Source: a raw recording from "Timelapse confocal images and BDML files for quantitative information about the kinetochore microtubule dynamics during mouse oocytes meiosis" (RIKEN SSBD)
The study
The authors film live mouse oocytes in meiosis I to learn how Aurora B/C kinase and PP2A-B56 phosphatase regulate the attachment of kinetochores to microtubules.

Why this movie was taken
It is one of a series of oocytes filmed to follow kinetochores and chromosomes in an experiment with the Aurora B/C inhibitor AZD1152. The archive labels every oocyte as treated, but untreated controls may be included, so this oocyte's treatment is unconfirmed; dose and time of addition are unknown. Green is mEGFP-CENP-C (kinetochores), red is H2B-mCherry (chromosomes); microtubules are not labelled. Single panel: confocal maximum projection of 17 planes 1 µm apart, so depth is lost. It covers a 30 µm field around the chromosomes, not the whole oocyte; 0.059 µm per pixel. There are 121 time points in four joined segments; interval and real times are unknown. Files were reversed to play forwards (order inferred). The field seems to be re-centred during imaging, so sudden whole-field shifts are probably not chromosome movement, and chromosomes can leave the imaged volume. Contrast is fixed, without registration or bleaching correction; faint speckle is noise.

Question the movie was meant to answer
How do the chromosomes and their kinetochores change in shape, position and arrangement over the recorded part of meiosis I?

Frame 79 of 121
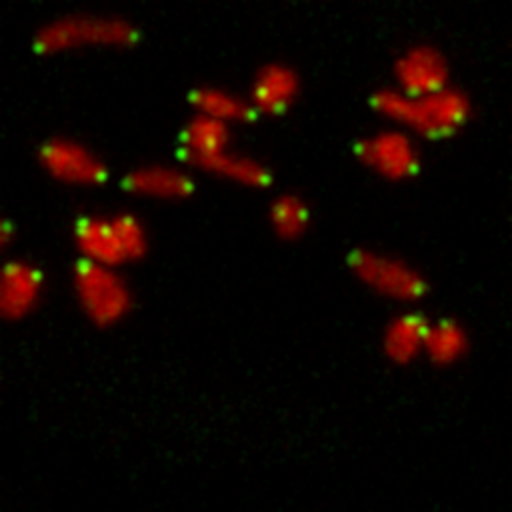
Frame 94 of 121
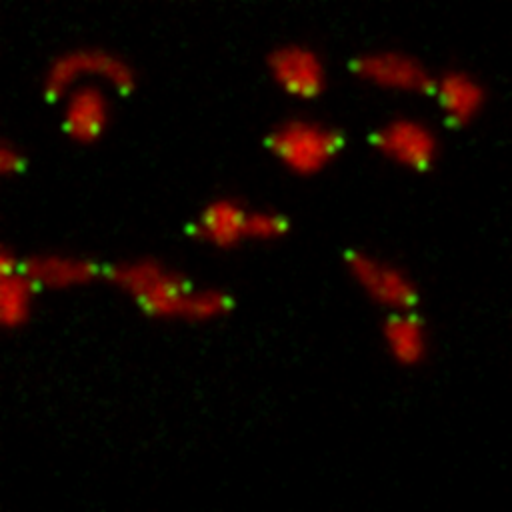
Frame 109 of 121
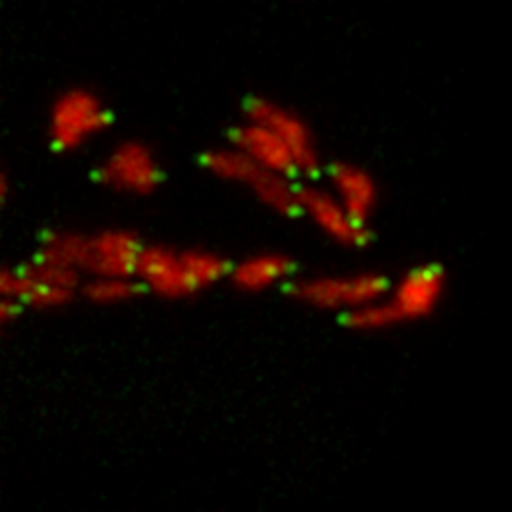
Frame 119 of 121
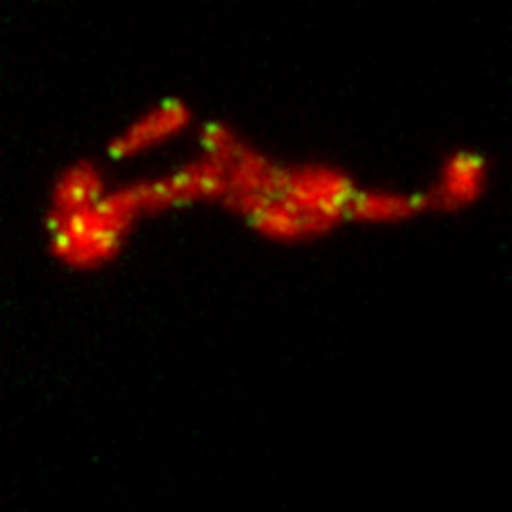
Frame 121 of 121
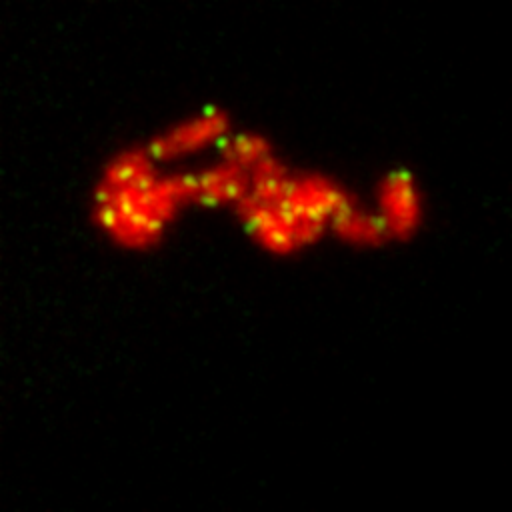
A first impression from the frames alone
Bivalents line up in series with kinetochores of neighbours nearly touching. Frames: bars lie end to end and a CENP-C focus of one sits almost against a focus of the next. This is seen in the lower file at frame 94 and between two bars at frame 103, and the file is nearly continuous by frames 109-110. Known: kinetochore fibres usually run toward poles alongside other chromosomes, and bivalents align side by side at the equator. Inference: neighbours may share or bridge fibres between facing kinetochores, so tension passes along a chain, or they may be stacked along one narrow bundle. I know of no standard stage that predicts a single file.

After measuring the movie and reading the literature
Unaligned chromosome pairs sometimes meet end to end
In a dividing mouse egg whose stretched chromosome pairs have not gathered at the middle, neighbouring pairs sometimes meet end to end about as often as chance predicts, and the same happens in three other eggs, so nothing shows that they are joined in a chain.

In meiosis I each homologous pair (bivalent) is pulled from both ends and normally settles at the spindle equator beside the others. The first reader saw stretched bivalents end to end, kinetochore focus almost against kinetochore focus, and suggested a chain sharing fibres and tension.

No test of that mechanism is possible here: microtubules are unlabelled, depth is lost and the frame interval is unknown. The maximum projection could itself create contacts, since foci apart in depth look adjacent. What can be tested is frequency, duration and steadiness.

The contacts are there: 0.83 µm in frame 94, 0.62 in frame 103, 0.87 in frame 101. Their frequency is ordinary. In six hand-paired frames there were 3, against 1.7 expected after shuffling bars along the axis (p = 0.24). The same test readily detects planted chains, but not a weak excess.

Of three junctions followed, two opened within 1-2 frames. In one, the same bars lay side by side in frame 102, met in 103, and were 2.15 and 4.36 µm apart in 104 and 105. The third could not be followed after three frames of contact. Bar lengths were too uncertain to judge tension.

The near-continuous strand at frames 109-110 is several overlapping rows, and coincides with fading foci and the drawing together of all chromosomes. L9 and L13 end similarly. I infer abnormal anaphase, consistent with Aurora B/C inhibition; treatment is unconfirmed.

All three other movies show end-to-end meetings. One result goes against a purely fleeting meeting: in L4, which later aligns and divides cleanly, two series of bars last 9-10 frames, and one in L13 lasts about 5. Yet in L4 the facing gaps fluctuate as much (SD 0.40 and 0.43 µm) as the distance between side-by-side neighbours (0.46), so facing ends are not held more firmly than other neighbours. Because it occurs in the aligning oocyte, it needs neither drug nor failed division.

The simplest account, at about 75%, is that bivalents not yet, or never, gathered at the equator lie along a common axis and meet by crowding. Stacking on shared bundles without mutual attachment remains a real alternative, and L4 is its best evidence.

The nearest paper I opened, PMC3937256, describes oscillating misalignment after loss of AURKC function; PMC3816256 links loss of kinetochore MCAK, which AZD1152 causes, to over-stretching. Neither, in the passages read, mentions end-to-end meetings; the probable source paper could not be read. What is new is descriptive: four oocytes, a handful of junctions.

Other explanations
1. Lasting shared or bridging fibre carrying tension along a chain (about 5%). FOR: gaps under 1 µm; lasting series in L4. AGAINST: 2 of 3 junctions here open to 1.5-4.4 µm within 1-2 frames; no excess over shuffling; L4 gaps no steadier than side-by-side distances. Needed tests that cannot be run: microtubule label, laser cutting.
2. Neighbours stacked on one shared bundle, without holding each other (about 15%). FOR: common axis; sliding from overlap to end-to-end and back; L4 inner rows lasting 9-10 frames. AGAINST: several parallel rows coexist, so no single bundle is needed. Not separable from the best explanation without microtubules.
3. Purely projection: foci microns apart in depth (about 5% as the whole account). The projection certainly could create contacts; not testable here because planes are lost.
4. Splicing or duplicated frames: unlikely. Correlation after shift is 0.57-0.82 with bulk shifts up to about 3 µm; gaps are measured within single frames.

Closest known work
Nearest opened: PMC3937256 (passages). Loss of AURKC function gives chromosomes oscillating between nearly aligned and misaligned in live oocytes; dominant-negative AURKC resembles AZD1152/ZM447439, with failed cytokinesis. Same: no stable plate, failed division. Differs: no end-to-end arrangement in the passages read. What is left as new is only the description of the meetings.
PMC3816256 (passages): AZD1152 removes kinetochore MCAK; lack of it in Sgol2-deficient oocytes gives excess bivalent stretching. Differs: no series arrangement in the passages read.
PMC12457643 (passages): spindle elongation stretches pairs toward opposite poles, earlier in the inner spindle region by its citation; fits the inner L4 rows.
PMC7253481 (passages): Prc1 at oocyte kinetochores; no neighbour link in the passages read.
PMC7363986 (passages): summary of Yoshida 2015.
PMC7924949 and PMC5845649 (not opened, abstracts only): bridging or interpolar bundles in mitosis.

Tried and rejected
Rejected my own earlier claim that meetings are brief everywhere: L4 has two series lasting 9-10 frames and L13 one of about 5. Dropped the claim that constant bar length argues against tension: hand-paired lengths scatter from 3.4 to 6.8 µm. Rejected restriction to drug-affected oocytes (L4). Following junction A past frame 95 was abandoned as ambiguous; frame 102 has two possible pairings, both reported. The first shift check failed on a software argument and was repeated. Searches for chains of bivalents or shared bundles found nothing matching.

